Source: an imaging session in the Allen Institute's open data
# Motor cortex before training: brief shared surges at the top of layer 2/3

With no task to perform, the excitatory network near the surface of this mouse's motor cortex kept jolting into action. About twelve times a minute, calcium rose across nearly the whole imaged field in roughly a tenth of a second, then fell halfway back in half a second. The surges kept no detectable beat. They began almost together in tissue rich and poor in a virally delivered light-sensitive channel, but were smaller and briefer in the poor part. Against this background one small source, a cell or a dendrite, rose with most surges, while another produced bouts of its own lasting several seconds.

These observations come from under four minutes of a depth scan in one animal. The scan shows the pooled activity of the tissue well and individual neurons poorly. The mouse was presumably awake, but behaviour was not available, so "spontaneous" here means only that no stimulus or task was logged.

## The circuit and the experiment

Layer 2/3 pyramidal neurons of motor cortex excite one another and drive the layer 5 neurons that carry commands out of the cortex. They fire sparingly: one intracellular study found an average of 0.6 spikes per second in quietly awake mice (Cell Reports, 2015; PMC4451462). They are also adaptable. In the brain-computer interface task for which this mouse was being prepared, the activity of a single layer 2/3 neuron moves a reward port, and mice learn within minutes to raise that activity (bioRxiv preprint, 2026; PMC12991118).

This mouse, a female of four and a half months, had very probably never met the task, since her water restriction is dated 46 days later. Her excitatory neurons made the green calcium indicator jGCaMP8s. Eight weeks earlier she had received a cranial window and a virus carrying ChRmine, an opsin that lets light excite neurons. The opsin was targeted to cell bodies and bore a red fluorescent tag. The tag does not sense calcium, so it provides a reference for changes in brightness that are not calcium signals.

A two-photon microscope recorded both colours at 58 frames per second in primary motor cortex. It stepped from a nominal 120 to 160 micrometres deep, near the border between layer 1 and layer 2/3, and stayed about ten seconds at each of 21 depths. Both colours dipped briefly at every step, confirming the timing. Leaving out those dips gives 208 seconds of activity. Many frames were poorly aligned, and the numbers below have the resulting flicker removed as far as possible.

Light was measured from 854 small spots, 164 of which looked like cell bodies to an automatic classifier, and from a patch of tissue around each spot. Their positions were not available. The patches consist largely of neuropil, the mesh of axons and dendrites between cells. In anaesthetised mice, neuropil calcium closely follows the local electrical field potential (Scientific Reports, 2023; PMC9950142). It is best read as the pooled activity of many neurons, some with cell bodies in deeper layers or far away.

## The network switches on quickly and fades slowly

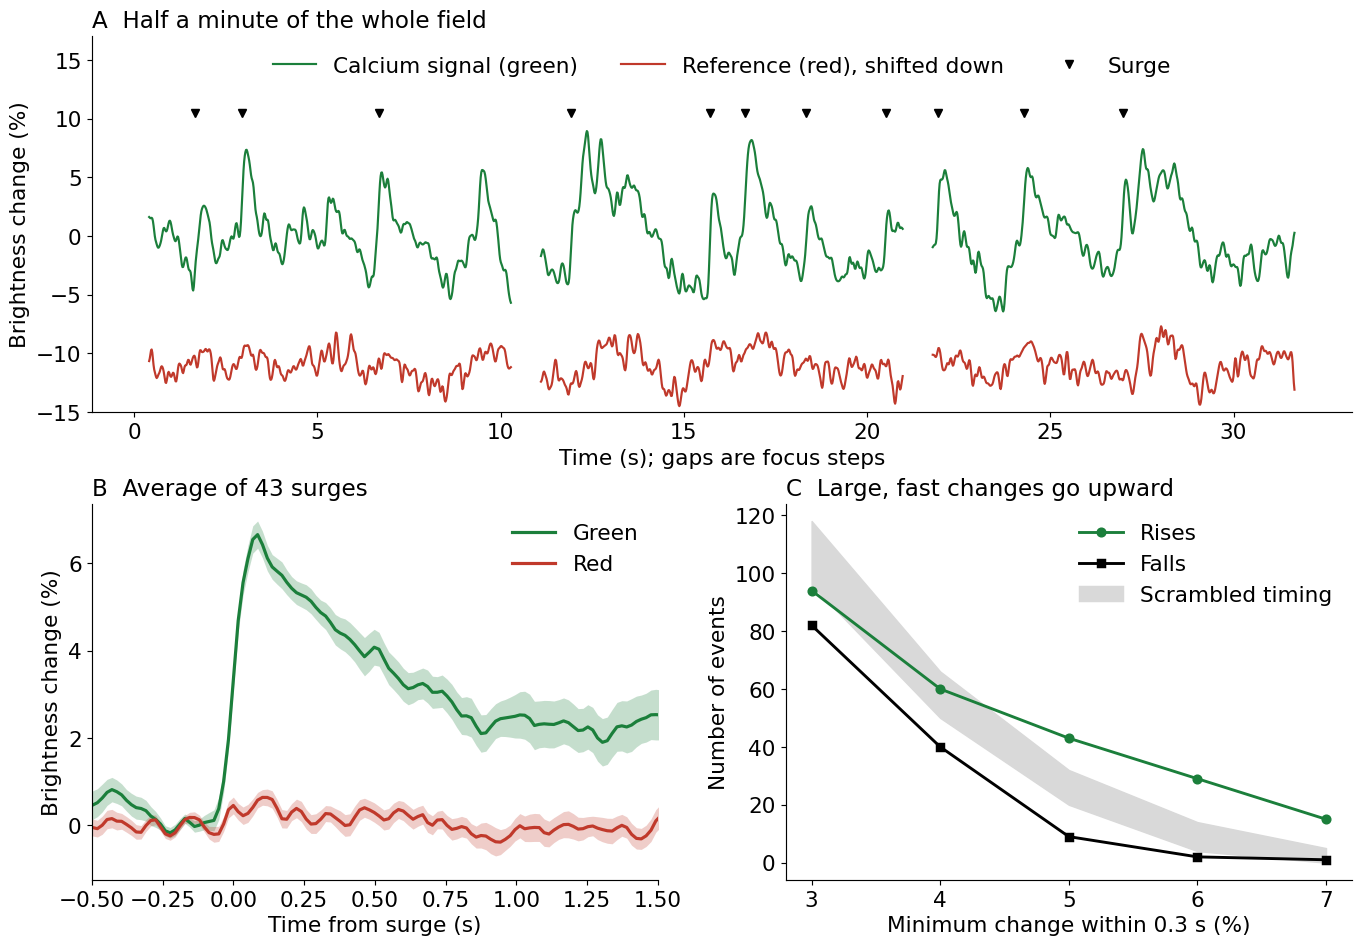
Panel A shows the busiest half minute of the scan. Counting a surge as a field-wide rise of at least 5% within 0.3 seconds, after allowing for the red reference, the network produced 43 surges, or 12.4 per minute. The median rise was 6.5% and the largest 9.4%. The average surge (panel B) climbed from a tenth to nine tenths of its height in 0.10 to 0.12 seconds. It lost half of that height in 0.5 seconds, with an uncertainty of about 0.4 to 0.7 seconds.

Choosing fast rises guarantees a fast-rising average, so the stronger evidence is the imbalance between rises and falls (panel C). Against the 43 rises there were only 9 equally large and fast falls. At 6% the count was 29 against 2. Signals with the same frequency content but scrambled timing gave about 25 rises of 5%, usually between 19 and 32. Rises were steeper than falls at 20 of the 21 depths, and the red reference had no such imbalance.

Part of the flicker was not calcium. The red reference varied by 1.0% (standard deviation) against 2.5% for green, and the two shared about a quarter of their variance. But when surges were picked from the green signal alone, green rose by 5.6% and red by only 1.0%. Tissue movement or a change in illumination should have affected both colours far more equally.

The probable mechanism is a short volley of firing in many excitatory neurons and their axons. The indicator reaches half its response to a spike in under 5 milliseconds (Nature, 2023; PMC10060165), so a rise of 100 milliseconds probably reflects the time over which spikes accumulate. The slow fall mixes continued firing with calcium removal and the indicator's own decay. It does not show that neurons fired for half a second.

## The surges keep no detectable beat

Successive surges at the same depth were a median of 2.7 seconds apart, although ten-second windows miss long pauses. The spread of these 23 intervals was 0.57 of their mean, within the range of 0.48 to 0.79 expected for randomly placed events. About 70% of the fluctuation lay below one cycle per second, with no dominant rhythm. The tissue also did not alternate between two distinct levels of brightness. Its values formed one broad hump, and rises of 4% were no more common than in scrambled signals, 60 against 58. The surges are thus the large end of a continuous range, and their rate depends on where the line is drawn.

The microscope did not appear to provoke them, though the moment of each focus step went unobserved. Five surges fell in the first two seconds at a new depth, where chance predicts about six. The upper, middle and lower thirds of the scan held 15, 16 and 12 surges, so the rate changed little with depth or elapsed time.

Other work shows that motor cortical neurons in quietly awake mice undergo large, slow swings of membrane potential, which shrink during movement (Cell Reports, 2015; PMC4451462). The surges could be the largest of these swings, when shared input carries many cells past threshold. They could equally accompany fidgets, whisking or moments of arousal. The red reference argues against an optical artefact of movement, but it cannot exclude real neural activity related to movement.

## Most of the field takes part

On average, 853 of the 854 patches brightened during surges. In a typical single surge 87% of patches rose, compared with 49% at random moments. One pattern, in which the patches brighten together, accounted for 54% of the slow variation in the neuropil once the red reference was allowed for. This held at depths that had not been used to define the pattern. The next strongest pattern accounted for only 7 to 9%.

Widely branching axons probably produce much of this unity, because every patch contains fibres from many of the same neurons. Neuropil in visual cortex is likewise far more correlated from place to place than the cell bodies within it (Frontiers in Neural Circuits, 2017; PMC5519560). A field-wide surge therefore need not mean that most neurons fire. Overlap between patches and blur in these images also exaggerate the unity, and would hide small local groups of active cells.

## Surges are smaller and briefer in opsin-poor tissue

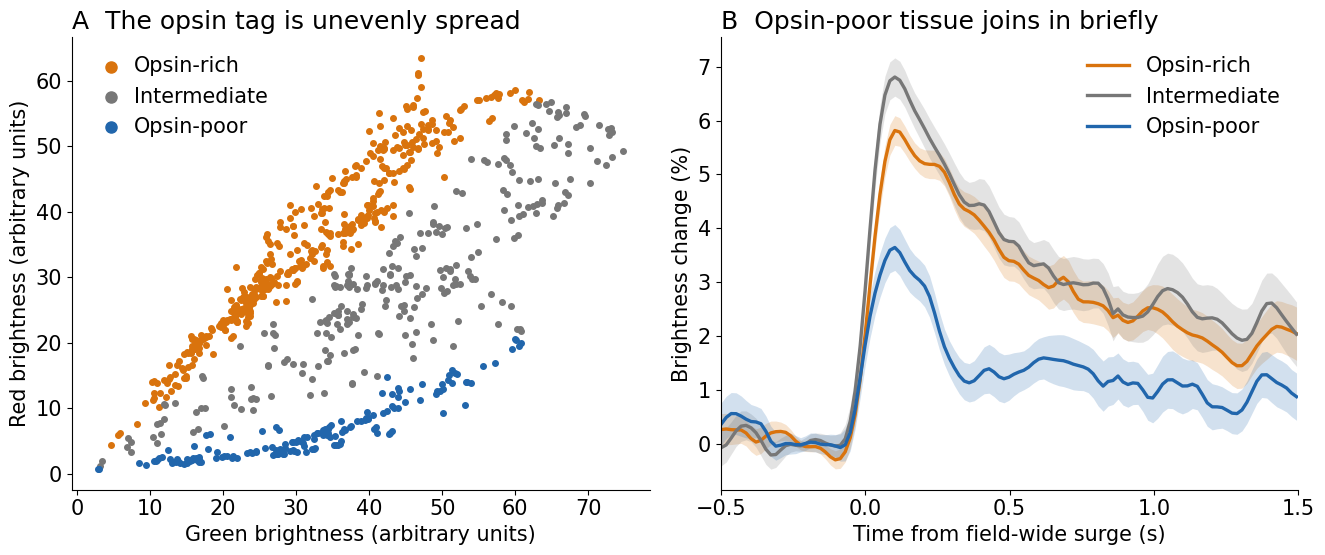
The red tag, taken here as a measure of opsin, was unevenly spread (panel A), as expected from a local injection. The 428 patches with the most red relative to green were about five times as red as the 160 with the least, while their average green brightness was almost identical. The other 266 were intermediate. Rich and poor tissue largely rose and fell together, with a correlation of 0.5 to 0.7 depending on how image misalignment is handled. Their surges began within about 30 milliseconds of each other.

They differed in what followed the onset (panel B). The average surge peaked at 5.8% in opsin-rich tissue, 6.8% in intermediate tissue and 3.7% in opsin-poor tissue. It took about 0.5 seconds to fall by half in the first two and 0.2 seconds in the last. That comparison works against the poor tissue, which makes up only a fifth of the patches and so has little say in what counts as a surge. Indeed, events picked in one part of the poor tissue were about equally large, near 3%, in the rest of it and in the rich tissue.

A smaller difference remains when no events are picked at all. Ongoing fluctuations measured 2.3% in rich tissue and 1.9% in poor tissue, and were larger in the rich tissue at 16 to 19 of the 21 depths, again depending on how misalignment is handled. They also lasted longer: the signal lost half its resemblance to its own past in 0.33 seconds, against 0.21 seconds. Both differences kept their direction in the best-aligned frames alone. Intermediate tissue resembled the rich, at 2.3% and 0.31 seconds, so it is the poor tissue that stands apart.

One guess is that the imaging laser weakly opens the opsin and helps neurons sustain a volley. Imaging at the wavelength used here can weakly activate another red-shifted opsin, C1V1 (Neurophotonics, 2026; PMC12831606). Against this, more opsin did not keep making surges larger, since they were largest in patches of intermediate redness. The three kinds of tissue are also different places, and may differ in input, true depth or the density of active cell bodies. The regional difference is measured, but its cause is open.

## Few cells stand out, and none is clearly suppressed

Only 15 of the 854 spots, including 9 of the 164 likely cell bodies, showed clear activity beyond the shared signal. No spot passed the same standard in red light or with its frames shuffled. Some of the 15 appear to be neighbours seeing the same source, so they probably represent fewer neurons.

This is a detection floor and cannot be read as the fraction of neurons that fire. The images were dim and poorly aligned, and each cell was in focus for only part of the scan. Artificial calcium events of 30%, added six times a minute, were detected in only 11% of the likely cell bodies. Events of 100% were detected in 97%. Large, repeated signals were therefore rare as recorded, while ordinary sparse firing would have passed unseen.

Of the 164 likely cell bodies, 162 tended to brighten with the field, and none reliably dimmed. They brightened no more than their surroundings, however, so most of this is probably neuropil light. Only a handful differed reliably from their surroundings, too few to define a suppressed or a recruited class. Inhibition of an already quiet neuron would in any case leave little trace in its calcium.

## A follower and a burster

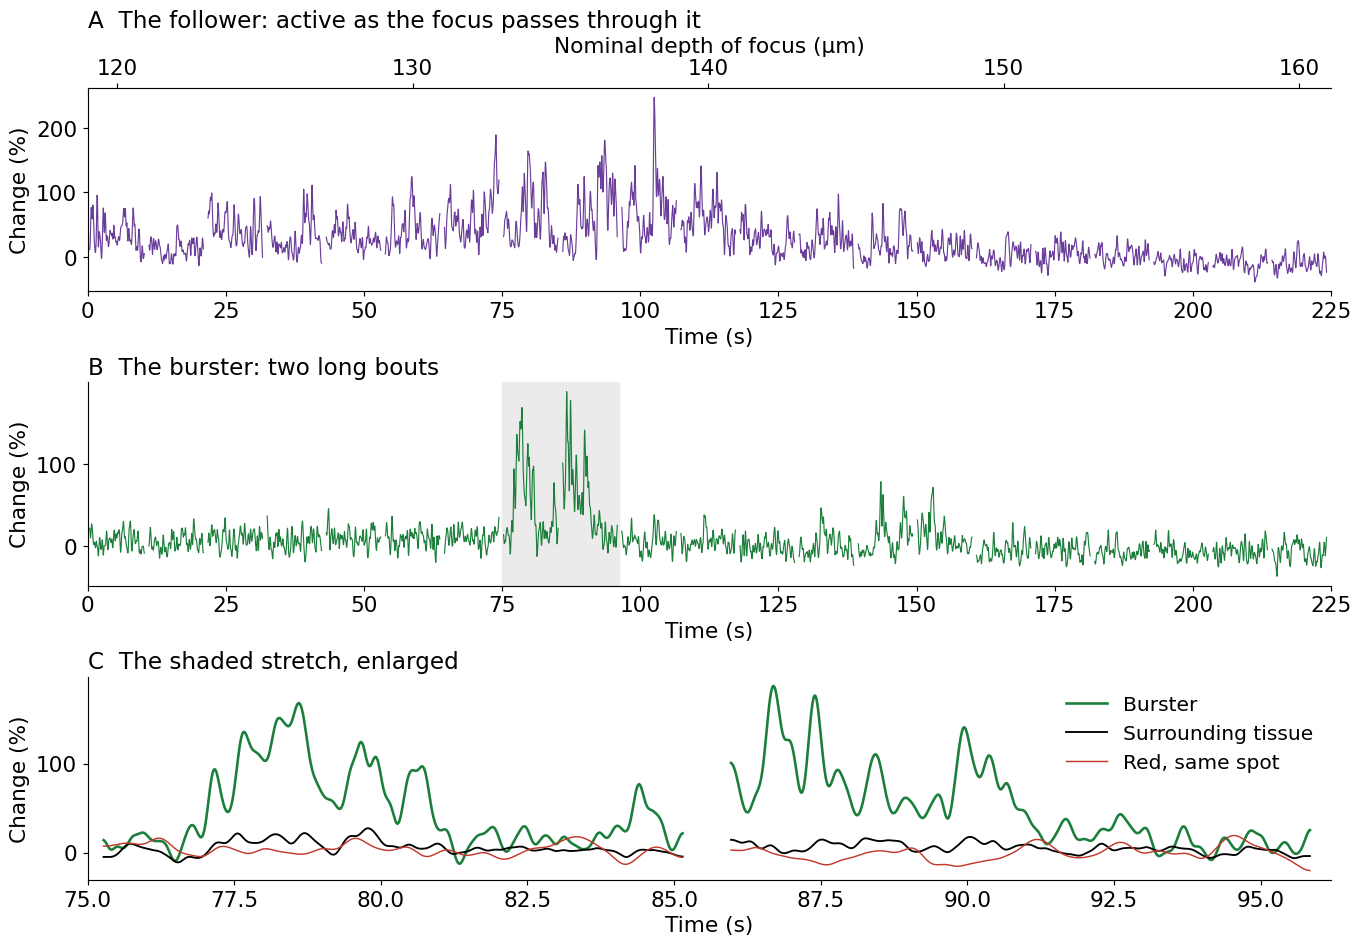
The two clearest sources behaved very differently. Neither was accepted as a cell body by the classifier, so each could be a neuron, a thick dendrite or a blend of neighbours.

The follower (panel A) was active again and again, with a peak about 250% above its baseline. Its signal was strongest between 130 and 138 micrometres and faded gradually below, as expected when the focus passes through a cell. At those depths it rose clearly during seven of ten field-wide surges, and by about 60% of its baseline on average across the ten. It also followed surges picked only in apparently distant tissue, so its own light did not create the match. Its moment-to-moment correlation with that tissue was a modest 0.25, just outside the chance range, and with the opsin-poor tissue it was near zero.

The burster (panels B and C) showed almost nothing for 75 seconds, when it may have been silent or out of focus. It then produced two bouts three seconds apart. The first lasted about four seconds, and the second five to seven, its start being interrupted by a focus step. The burster averaged 88% and 74% above baseline during them and peaked near 190%. The surrounding tissue rose by only 11% and 7%, and red light at the same spot changed on average by about 5% or less. Smaller events appeared about a minute later and 10 micrometres deeper, possibly from the same cell. Across nine surges at the depths where it was active, its average change was zero, although it rose strongly during one. Its correlation with distant tissue, 0.10, was within chance.

The bouts lasted roughly ten times as long as a surge takes to fall by half, and probably reflect repeated firing. A sustained input that the wider network did not share could drive this, as could the cell's own excitability. Neurons strongly and weakly coupled to the population are known to coexist in rat motor cortex, where those most related to body movement are weakly coupled (Nature Communications, 2019; PMC6450901). The burster may have been signalling an unobserved movement, but that is a guess. Two sources and about ten surges each can illustrate such a contrast without establishing it.

## A possible echo three seconds later

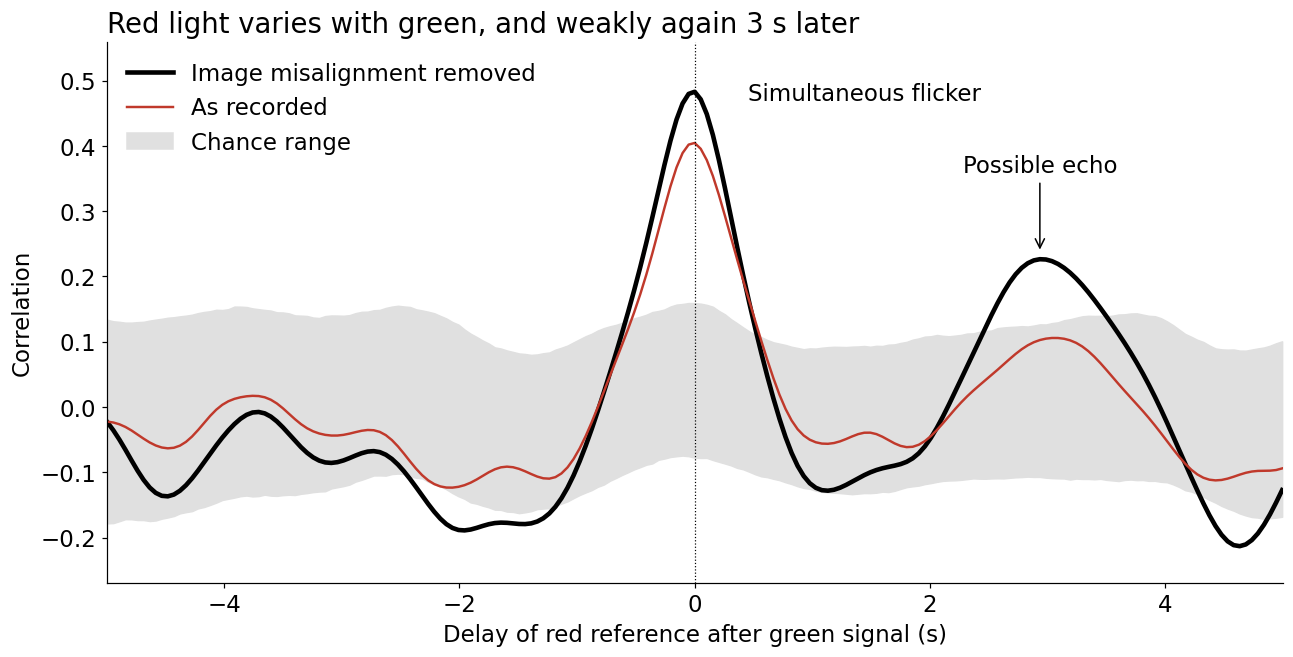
Red and green light were most alike at the same instant, with a correlation near 0.5, which is the shared flicker described earlier. Unexpectedly, red light also tended to be brighter 2.9 seconds after green was high. This correlation was weak, 0.23, but only about 1% of mismatched pairings of recording stretches produced one as large at any delay. It appeared near three seconds in both halves of the scan, and green light leaking into the red detector would have no delay. It emerged only once image misalignment was thoroughly removed, however. As recorded it was 0.11, within chance, and dips at other delays were nearly as large as the peak.

If the echo is real, blood vessels are a plausible cause. They respond to neural activity over seconds, and changes in the light they block alter the fluorescence seen in two-photon imaging (eLife, 2025; PMC12119086). Dilation should dim the tissue, however. There was only a marginal dimming at about one second, so the later brightening would have to be a rebound. The echo was also absent after the large surges taken alone, and slow shifts of posture could produce it. It is the most tentative finding here.

## What this says about the untrained circuit

In this mouse, the excitatory tissue of upper motor cortex had a strong common signal before any known training: abrupt, irregular and shared across most of the field, with regional differences in size and persistence. At least one source could be intensely active for seconds while the tissue around it barely changed. If that holds more widely, a single neuron could gain activity in two ways during learning, by joining shared volleys more strongly or by firing more on its own. The two sources here hint that both kinds of activity exist beforehand. This scan cannot say which one learning uses.

